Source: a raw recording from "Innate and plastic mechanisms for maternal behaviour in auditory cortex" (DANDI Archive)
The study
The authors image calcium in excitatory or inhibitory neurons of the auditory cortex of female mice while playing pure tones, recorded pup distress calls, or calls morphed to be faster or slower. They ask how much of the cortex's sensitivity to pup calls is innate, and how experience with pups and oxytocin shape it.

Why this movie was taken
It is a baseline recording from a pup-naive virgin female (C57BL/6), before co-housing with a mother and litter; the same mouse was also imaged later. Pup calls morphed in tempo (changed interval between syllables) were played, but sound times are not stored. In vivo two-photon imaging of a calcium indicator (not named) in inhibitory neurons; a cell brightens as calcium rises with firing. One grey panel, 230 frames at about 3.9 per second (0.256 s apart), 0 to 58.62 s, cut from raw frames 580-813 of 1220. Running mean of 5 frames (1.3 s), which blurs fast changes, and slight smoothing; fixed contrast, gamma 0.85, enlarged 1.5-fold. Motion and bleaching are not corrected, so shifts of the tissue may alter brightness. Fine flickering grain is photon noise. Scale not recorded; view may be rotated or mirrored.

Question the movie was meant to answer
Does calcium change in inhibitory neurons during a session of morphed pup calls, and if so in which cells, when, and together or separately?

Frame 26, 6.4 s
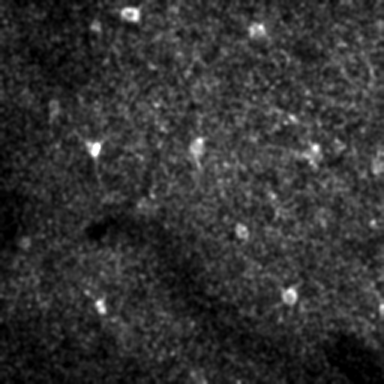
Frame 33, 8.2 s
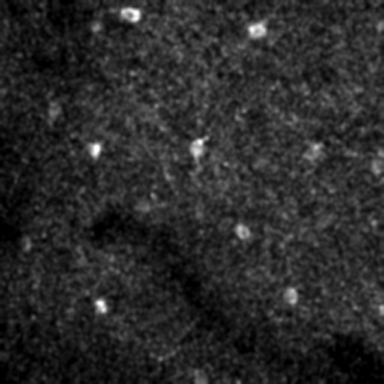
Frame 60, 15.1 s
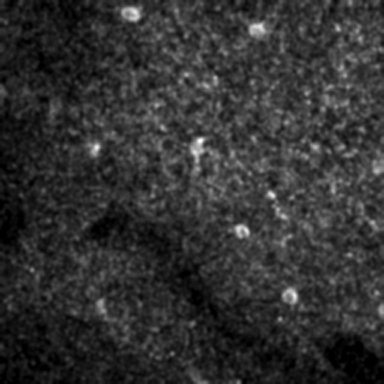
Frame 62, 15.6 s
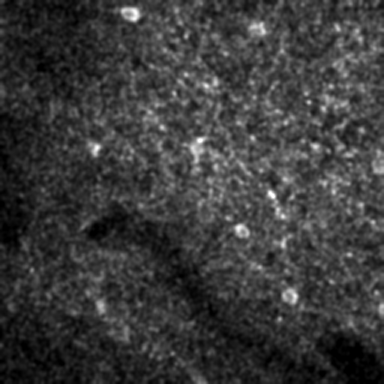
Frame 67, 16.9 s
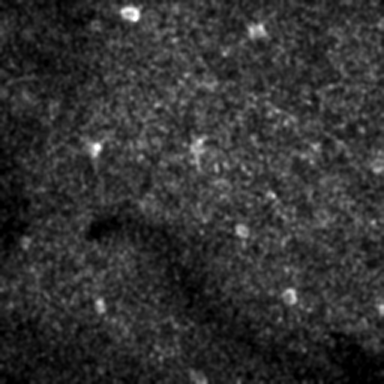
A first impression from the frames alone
The 35 s somatic event falls where the fourth regular onset is due, so somata may have answered about 1.5 s before the neuropil. In my notes the onsets near 4.6, 14.8, 24.8-25.1, 45.3 and 55.3-55.8 s lie close to a grid of about 10.2 s. That grid predicts a fourth onset near 35.2 s. Several somata brighten at about 35.1 s (triangular, across-neurite, compact, one far cell), while the neuropil stays flat until about 36.6 s. I had treated these as two separate events. They may be one driven event in which cell bodies lead and the neuropil follows late and weakly, the reverse of the second rise, where neuropil led. If so, onsets are more regular than peaks (5.9, 15.9, 27.4, 37.6, 47.1, 57.3 s). The peak delay would then vary from about 1 to 2.6 s, longest for rises 3 and 4. Variable delay, and the two-step third rise, could reflect calls of different tempo or duration, but this is inference. A small sideways step at 33-34.5 s is a competing cause.

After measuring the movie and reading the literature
Cells brightened before the sound was due
Brightening in this mouse's auditory cortex follows a 10.24-second cycle that fits a sound playback schedule, but most of the cell bodies that lit up together near 35 s had begun before the fourth sound should have started, so they were probably not a fast answer to it.

Two tests that could decide this cannot be run: sound times are not stored, and focus cannot be tracked in one plane. The result below rests on an inferred schedule.

When sound is repeated, the mesh of fibres between cell bodies (neuropil) in cortex often brightens on schedule, while single cells answer unreliably. The first reader saw about 10.2 s spacing and proposed that somata brightening near 35 s were an early answer to the fourth sound, with neuropil following late.

The spacing is real: all six neuropil rises fit a 40-frame period, 10.24 s, and 1220 frames equal 30 such cycles plus 20. Neuropil of two of five other movies shows the period significantly, the tone movie at a different phase. In the same mouse later, response times are not exactly on multiples of 40. I infer a playback schedule; its phase is known only from the responses.

The 35 s event is also real: 10 of 15 regions rise by more than 1.5 SD after motion correction. The claimed order fails. The fourth sound is due at raw frame 720 (35.33 s). The averaged frame at 34.56 s holds no data from that frame onward, yet 7 of the 10 risers had already made at least 40% of their rise. The running mean therefore cannot have created the lead relative to raw frame 720. Neuropil was not flat either: it rose about 6% in the same interval, and again after the sound was due. Similar synchronous steps with small neuropil changes occur off the grid. Across 27 assumed cycles in five pup-call movies, somata led neuropil on two.

Evidence against my reading is as follows. If rise 4's sound came 1-2 s early, the argument falls. Three of ten risers brightened mostly after the bound. One cell, top2, leads neuropil on four of five other rises. The pre-sound rise is not rare for this clip. Five of 15 regions merely recover from a dip that coincides with a 0.51-pixel tissue step. Lateral motion predicts little of the rise in the leading cells, but exceeds it in two others, and fine contrast changes slightly, so a focus shift remains possible.

Onsets are more regular than peaks clearly only if rise 4 is left out. Whether delay follows call length is untested. Reliable neuropil beside variable somata is known from visual cortex (PMC5519560). What remains is a probable 40-frame schedule for an unannotated recording, and a coincidence on one cycle of one clip.

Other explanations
(a) Finder's reading, one driven event with somata leading and neuropil following: about 0.05. For: close to a grid point; some further rise after the due time (0.6-1.5 SD in four cells); 3 of 10 risers come mostly after the bound. Against: 7 of 10 risers are too early, neuropil shares the early rise, and the order appears on 2 of 27 cycles.
(b) Tissue motion or focus change: about 0.22 as main cause, likely a contributor to the dip. For: the 0.51 px step at 33.5 s, second largest in the clip, coincides with the minima; 5 of 15 ROIs only recover from the dip. Against: the rise survives lateral correction; motion fitted on quiet frames predicts 35 of 339 (triangular), 5 of 202 (top2), 15 of 103 (compact), 62 of 140 (right) units, though more than the whole step in star (43 of 12) and bottom (131 of 36); vessel correlation 0.969 to 0.970, but fine contrast rises 0.145 to 0.152, which a focus change could also give. A z shift cannot be excluded from one plane.
(c) Anticipation of a regular sound: about 0.03. Seen on one rise only.
(d) Peak delay and width set by call length or tempo: possible partial cause of variable shape (about 0.4, not exclusive of the above). The session name may list three stimuli, but its meaning and order are unknown; untested.
(e) Pre-sound activity weakening the response: no relation over 15 cycles in three movies (rho 0.08, p=0.78).

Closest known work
Nearest opened: PMC5519560 (passages): V1 neuropil responses to gratings are stronger and more reliable than those of neighbouring somata. Same: neuropil marks cycles more consistently than single cells. Differs: V1, visual stimuli, cells not limited to interneurons. Left as new: only the recovered 40-frame period of this unannotated recording, which is probably just the playback schedule.
PMC5758803 (opened, passages): A1 'echo' responses at expected times after regular 2 s tone trains; differs in interval and in coming after the train.
PMC12953763 (opened, passages): omission responses time-locked to expected onset; here activity starts before it.
PMC7318612 (opened, abstract and key points): z motion alters intensity of small structures in VIP interneuron imaging; bears on rival b.
PMC8387235 (opened, passages): co-housing and cortical responses; no soma-neuropil timing in passages read.
PMC12685297 (not opened; search abstract): variable AC ensembles from trial to trial.

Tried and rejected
Hinge lead times for single cells: biased early by about 0.4-0.9 s in simulation; replaced by a bound needing no fit. Four cells were first chosen because they rose; redone on all 15 ROIs. Grid phase as universal: rejected. In 906 half-rises fall at -4, 1 (soma) or 2 (neuropil), 0, 0 and -2 frames, so multiples of 40 are not the exact sound time there; 477 best phase is 18. First-crossing onsets in the main clip: +1, 0, -2, -3, +1, 0 frames, rise 4 crossing early because of the pre-sound neuropil rise. My first draft called off-grid steps soma-only; a check shows neuropil changes with them, so this was withdrawn. Lateral motion as full explanation: too small for the leading cells. Pre-sound activity suppressing responses: no relation. A bump 5-7 s after onsets: post hoc windows, no null run, not claimed. Cannot be run here: unaveraged frames, z tracking, stimulus log, full 1220 frames. Script errors in checks were rerun in 13 and 27.

